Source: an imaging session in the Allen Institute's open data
# A motor cortex neuron is paid for bursting, and starts bursting after the payment

For eleven minutes, one neuron in the motor cortex of a thirsty mouse controlled a water spout. Whenever the cell grew active, the spout stepped closer. Such an arrangement usually teaches a cell to fire harder just before the reward. This cell changed abruptly two minutes into the task, but its clearest change came on the other side of the reward. It had been nearly silent while the mouse drank. From the seventh reward onward it was more than four times as active during drinking, when its activity could only delay the next trial.

In the seconds that counted, it did no better than it would have done by simply carrying on as it had at rest. Its neighbours, meanwhile, followed drinking and movement in groups that existed before the task began, though one of them lost and regained its drinking response just as abruptly. The session shows how a neuron's relation to behaviour can change within a minute while the broad pattern of activity around it holds. It also shows how a rise and fall in success can occur with little evidence of skill gained or lost.

## The circuit and the task

The cells lay about 120 µm deep in primary motor cortex, near the top of layer 2/3, in a field about half a millimetre wide. Excitatory neurons in this layer combine input from sensory cortex, thalamus and one another, and feed the deeper layers that send commands out of the cortex.

The mouse, a five-month-old male, made the calcium indicator XCaMP-G in cells with a history of expressing the glutamate transporter VGLUT2. Cortical neurons use this transporter early in life and largely replace it with VGLUT1 (PLoS One, 2012, PMC3511412). The labelled cells are therefore probably ordinary excitatory neurons, marked during development. They also carried a light-gated channel, but no stimulation was recorded here.

The experimenter picked 32 presumed cells, which were imaged 30 times a second, first for 141 seconds of rest and then for 60 complete trials. One was the conditioned neuron; the other 31 are called its neighbours. Each trial began with the spout withdrawing and a tone. The conditioned neuron then had ten seconds, the working period, to bring the spout about 6 mm closer by exceeding a fixed brightness threshold. A lick on the arrived spout released water, and the next trial then waited until the cell had been quiet for 0.2 seconds. The mouse earned 40 rewards, and its first lick came a median of 0.37 seconds after arrival.

In published work on this task, mice improve over tens of trials, and the conditioned neuron gains more activity than its neighbours in the last second before reward (Daie and colleagues, bioRxiv, 2026). How much practice this mouse had had is not recorded. Activity below is given as the percentage by which fluorescence, including any glow from surrounding tissue, exceeds a cell's own running baseline.

## The conditioned neuron switches on during drinking

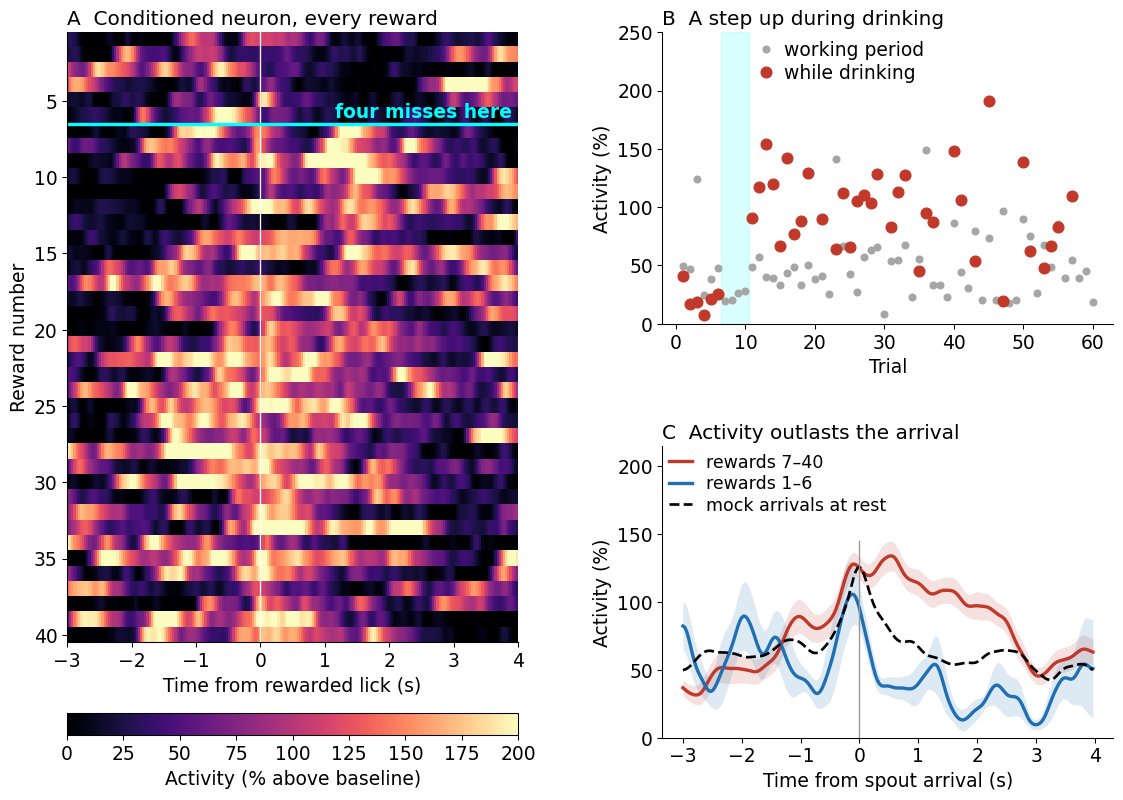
The first six trials all succeeded. In each, the conditioned neuron brought the spout in and then fell quiet, averaging 22% from 0.3 to 2.5 seconds after the rewarded lick. It then almost stopped firing, with three bursts in 48 seconds, and the mouse missed four trials in a row.

At the next reward the cell behaved differently, and it stayed that way. Its activity during drinking averaged 98% over the remaining 34 rewards, and on 33 of them it exceeded the highest of the first six (panels A and B). A step this sharp, placed anywhere in the sequence, arose in fewer than one in a thousand shuffles of reward order. The cell gained 77 percentage points. No neighbour gained more than 20, but one, the fast cell described below, lost 88.

From then on, the time from spout arrival to 2.5 seconds after the lick filled 18% of the session but held 42% of the conditioned neuron's above-threshold signal. This had a small cost: the cell held up the next trial after 29 of the 34 rewards, adding 0.7 seconds per reward on average.

Some activity after arrival is expected, because a burst delivers the spout and calcium takes time to clear. But when the same delivery rule is applied to the cell's resting activity, the resulting mock arrivals are followed by a return to the ordinary level in about a second. From 0.5 to 2.5 seconds after real arrivals the cell averaged 107%, against 62% after mock ones (panel C). It was producing fresh bursts.

The activity was tied to licking. On the 11 trials when the mouse waited more than 0.6 seconds to collect, the cell rose again at the lick itself, from 65% to 116%. That brief rise was already present before the switch; what changed was the activity that followed it. After the switch, rewards with more licks also brought more activity (rank correlation 0.58). Yet the amount of licking cannot explain the switch, since the mouse made about 11 licks in the first two seconds of the early rewards and about 10 in the later ones. It did become quicker to start, from a median of 1.1 seconds to 0.36, but even the later slow collections brought 77% activity.

Licking shakes the brain, yet the difference was still there 1.5 to 2.5 seconds after the lick, when the tissue had settled (11% before the switch, 85% after). The first two trials were up to 8 µm out of focus, but the next four were just as quiet during drinking. The image also shifted about 4 µm sideways during the four misses, so an optical contribution cannot be excluded, although the cell's bursts were of similar height on either side of the shift.

A plausible mechanism is that the cell became coupled to inputs active around collecting water. Reward could strengthen whatever input was recently active, without distinguishing approach from consumption. Alternatively, a minute without water may have changed the mouse's posture or style of licking in a way this cell happens to follow. Both are guesses, and the comparison rests on six early rewards. Daie and colleagues also saw increased activity after reward, which they read as the lingering of earlier activity. Here the later part dominated.

## Success rises and falls with little sign of skill

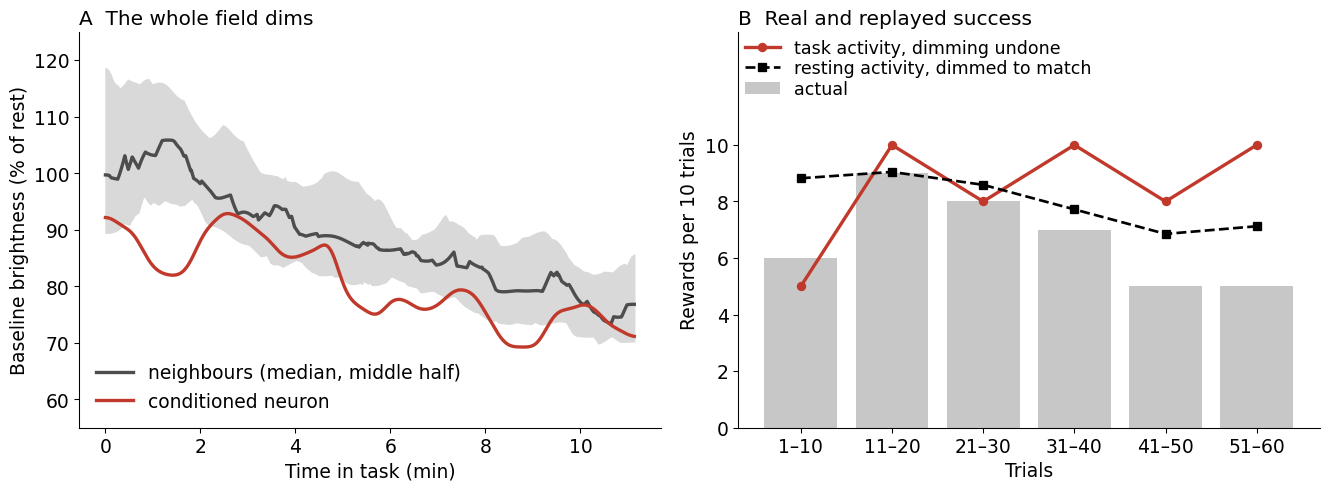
Rewards in successive blocks of ten trials numbered 6, 9, 8, 7, 5 and 5. Between the first two blocks, the conditioned neuron's mean activity rose from 35% to 61%, while no neighbour gained more than 7 points. Taken alone, that looks like rapid, selective learning.

But the cell had already averaged 55% at rest. It burst 24 times a minute then, and 20 times a minute from trial 11 onward. Its bursts lasted about half a second and were equally tall in both conditions, 162% and 165%. In the working period it averaged 46% on the first six trials, 24% during the four misses, and 44% thereafter. The apparent improvement was mostly recovery from a lull, plus the new activity during drinking. There was a hint of the textbook change: activity in the 1.5 seconds before arrival went from 64% to 90%, a gain that six early rewards can neither establish nor exclude (p = 0.26).

The spout's rule can be replayed on any stretch of activity, and a version fitted to this session reproduces 56 of the 60 real outcomes. Resting activity, scaled to the cell's brightness on each trial, would have earned about 48 rewards, against the real 40 (panel B). That estimate may be generous, because the rest was short and conditioned neurons are chosen for being active. Task activity with trials started at random nearby times would have earned about 43, with a range of 38 to 49. The cell thus gained nothing detectable from its timing relative to the cue. There was probably little pressure to improve. The threshold lay near the cell's median resting brightness, and about a third of the spout's steps came from momentary flickers across it, probably mostly measurement noise.

Dimming can explain much of the late decline. All 32 cells dimmed during the task, by a median of 23%, and the conditioned neuron ended at 74% of its resting brightness (panel A). The threshold stayed fixed. To cross it, the cell had to rise 62% above baseline in the second block, but 95% in the last. Its activity relative to baseline slipped only slightly, with no reliable trend after trial 10.

Restoring the brightness of the second block raises the replayed score for the last 20 trials from 11 to 18, or to 15 if the correction is taken from the neighbours. The real score was 10. Bleaching or a gradual loss of optical clarity probably made the task harder as it went on. Fading thirst may have added to this, since lick bouts shortened a little, but the mouse still collected every reward it earned.

## Neighbours say little before the mouse acts

The start of a trial produced a small, brief rise. Seven neighbours increased reliably, by 5 to 12 points, and the conditioned neuron increased by 23. The rise began about a tenth of a second before the tone, just after the spout started to withdraw, and the brain barely moved at that time. The noise or touch of the moving spout is the likelier trigger, with a startle or whisker movement as a possible intermediary.

One to two seconds after the tone, the conditioned neuron sank to 32%, against about 45% for all time outside drinking (p = 0.02). This modest pause was clear after rewarded trials, at 27%, and not after misses, at 42%. It was no deeper after stronger drinking bursts, which argues against simple fatigue of the cell. It may instead reflect the mouse settling after a drink.

The cell's state before the trial carried at most a weak forecast. In the second before the spout withdrew, it averaged 53% ahead of successes and 25% ahead of misses (p = 0.008). One second earlier there was no such advantage (42% against 50%), and the neighbours' mean activity forecast nothing. The cell's fluctuations lasted only about two seconds, so the likely explanation is a bout of bursts running on into the trial, rather than a lasting state of readiness.

Nor did the neighbours build up much towards the lick. From 0.5 to 0.1 seconds before contact, their average rose by only 3 points, and none rose reliably by itself. The conditioned neuron stood 52 points above its earlier level, as the rule of the task nearly guarantees. The bursts that delivered the spout were not part of a surge across the sampled cells.

## Drinking sets off a sequence lasting several seconds

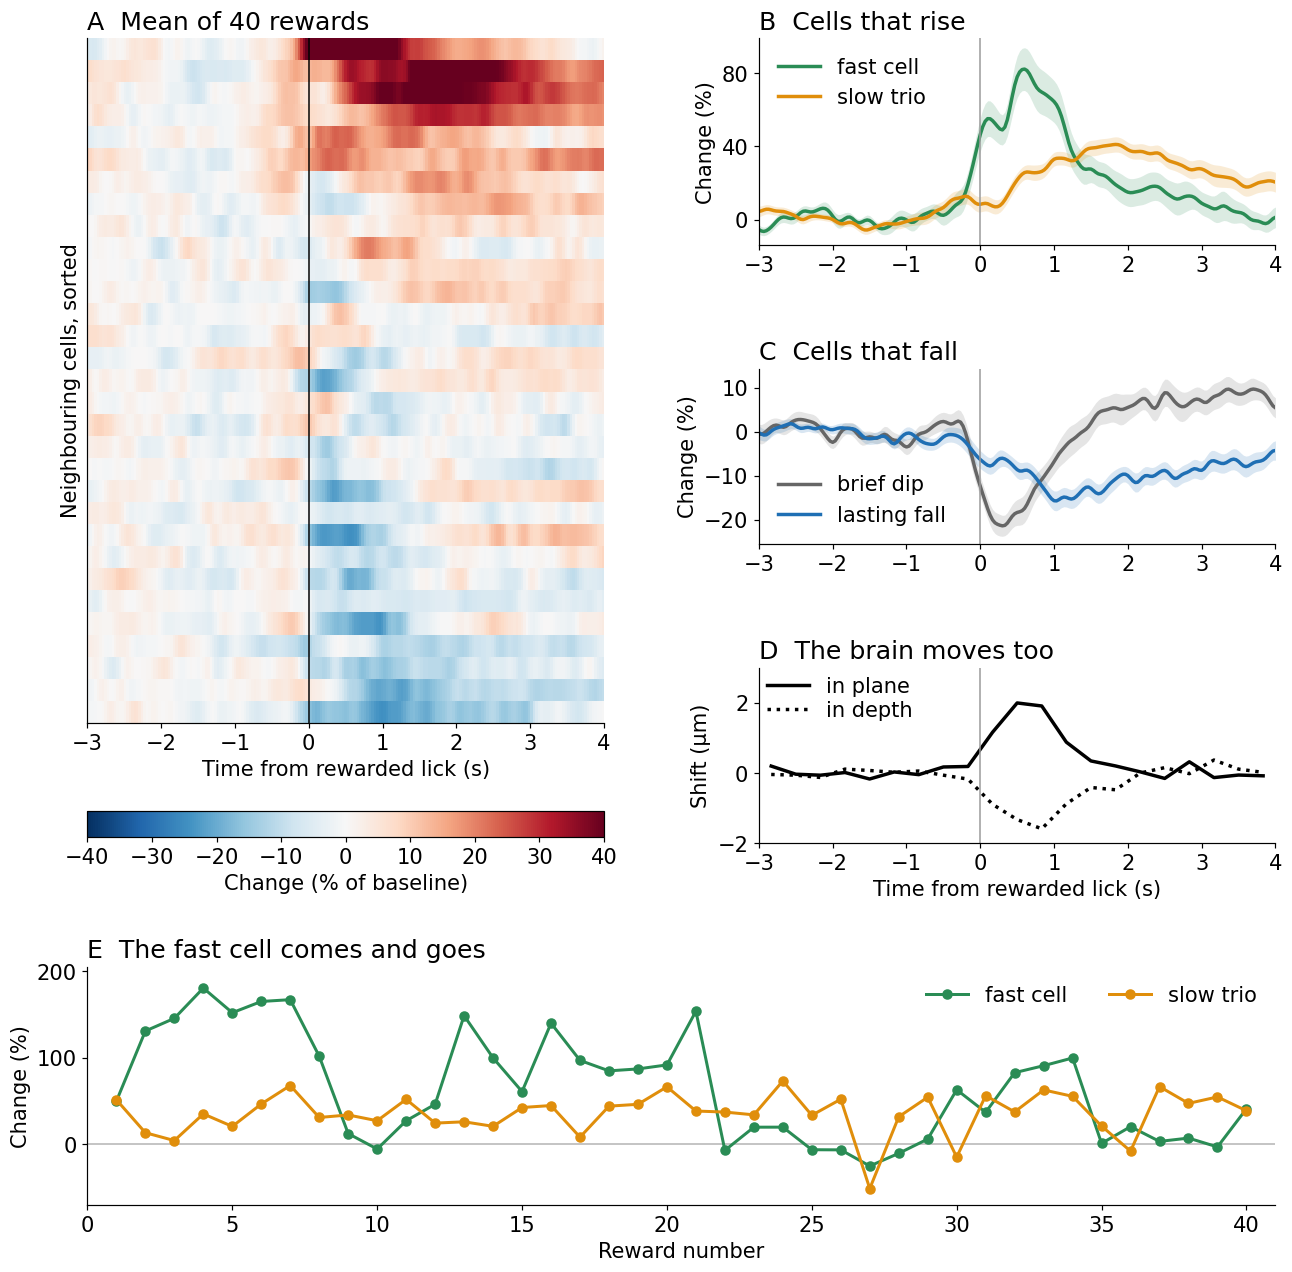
Once the tongue touched the spout, the picture changed. The signals of 24 of the 31 neighbours rose or fell reliably within three seconds, compared with randomly shifted reward times (panel A). The pattern repeated between odd and even rewards, with a correlation of 0.85. Rises and falls nearly cancelled at first, so the population average hid most of it.

One fast cell began rising about 0.2 seconds before contact, peaked 80 points up at 0.6 seconds, and had fallen halfway by 1.2 seconds. Three others, a slow trio, reached a peak of 41 points at 1.8 seconds and stayed above half of that until about four seconds (panel B). The trio responded on 37 of 40 rewards. In the late window, from 1.5 to 3 seconds, seven neighbours were raised and four lowered.

Not all of this is neural. In the first second of licking the brain shifted by about 2 µm sideways and 1.6 µm in depth (panel D). Eleven neighbours dimmed in the first 0.6 seconds, and the briefest dips mirror the displacement closely enough that they should not be read as inhibition (panel C). Motion may also add to the fast cell's signal. The trio's peak and the lasting falls are better evidence, because they persist after the tissue has returned.

The two kinds of rising cell aged differently (panel E). The trio's response held up, at 33 points over the first ten rewards and 43 over the last ten. The fast cell's shrank from 107 to 37, but not steadily. It came in three runs, averaging 149 points on rewards 2 to 8, 107 on rewards 13 to 21 and 75 on rewards 30 to 34, and nearly vanished after each. Motor cortex pyramidal cells habituate to reward over days of training (Lee and colleagues, eLife, 2022), but habituation alone would not bring a response back twice. The cell may follow a movement that the mouse adopted and dropped, though its sharpest fall coincided with another small shift of the image.

The sequence may reflect successive parts of the act: reaching with the tongue, then lapping, then swallowing and resettling the body. Because water always came with a lick, this session cannot separate reward from the movements that collect it.

## The groups were there before the task

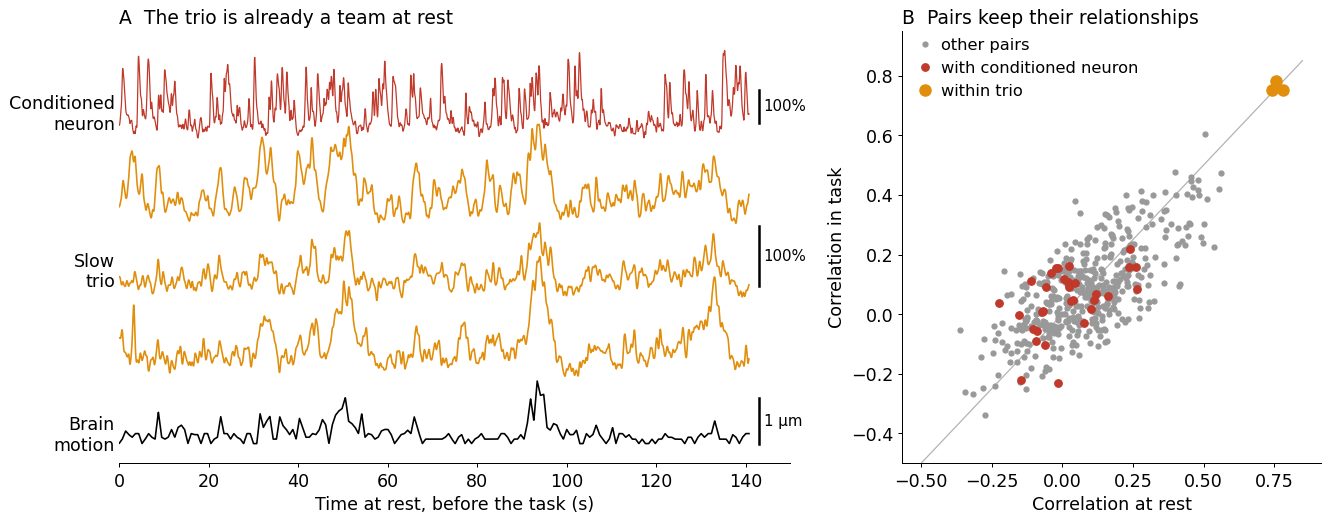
The trio did not need water to act together. At rest its members rose and fell in near unison, with pairwise correlations of 0.74 to 0.78. During the task the values were 0.75 to 0.78, while the average pair in the field had only 0.09. About 0.5 remained after discounting the signal common to the whole field, so a field-wide glow is not the whole explanation. The three shared almost no frame-to-frame noise, which rules out one patch measured three times, though not separate parts of one branching cell.

At rest the trio's largest swells came when the brain jostled, presumably because the mouse moved (panel A). Its activity correlated with that jostling at about 0.6 during rest and 0.4 in the task outside drinking, beyond all time-shifted comparisons. Displacement itself is an unlikely source, because the larger shift at the first lick produced no matching peak. The trio probably shares an input that reports body movement or the arousal that accompanies it. On this reading, its reliable response to reward is one instance of a general response to moving. No pupil or body measurements were available to separate the two possibilities.

The same stability held across the field. Over all 496 pairs, correlation at rest predicted correlation in the task with a coefficient of 0.73 (panel B). The match was 0.69 without the trio, 0.72 without the field's common signal, and 0.67 in still periods away from drinking. Existing connections and shared inputs probably set much of who is active with whom, though local background glow could contribute. Eleven minutes of conditioning did not overturn the pattern.

The conditioned neuron stood outside the strong groups. Its correlations with neighbours in the task ran from −0.23 to 0.22, and it followed the jostling at rest only weakly. The other cells together predicted 14% of its variance in held-out stretches of the task, against 26% for the median neighbour and 64 to 70% for members of the trio. Such independence was not unusual: eight neighbours were less predictable still, including the fast cell at 3%. These cells probably depend mainly on inputs that the others do not share, or on their own excitability.

Loose ties to the group may be why the conditioned neuron and the fast cell could change so sharply while the broad pattern held. This is a conjecture from two cells in one mouse, and since only one of them controlled the spout, an abrupt change is not by itself evidence of conditioning. What the session does show is that a large and lasting change in a conditioned neuron need not be a useful one: here it fell mostly in the seconds after the water had already been won.

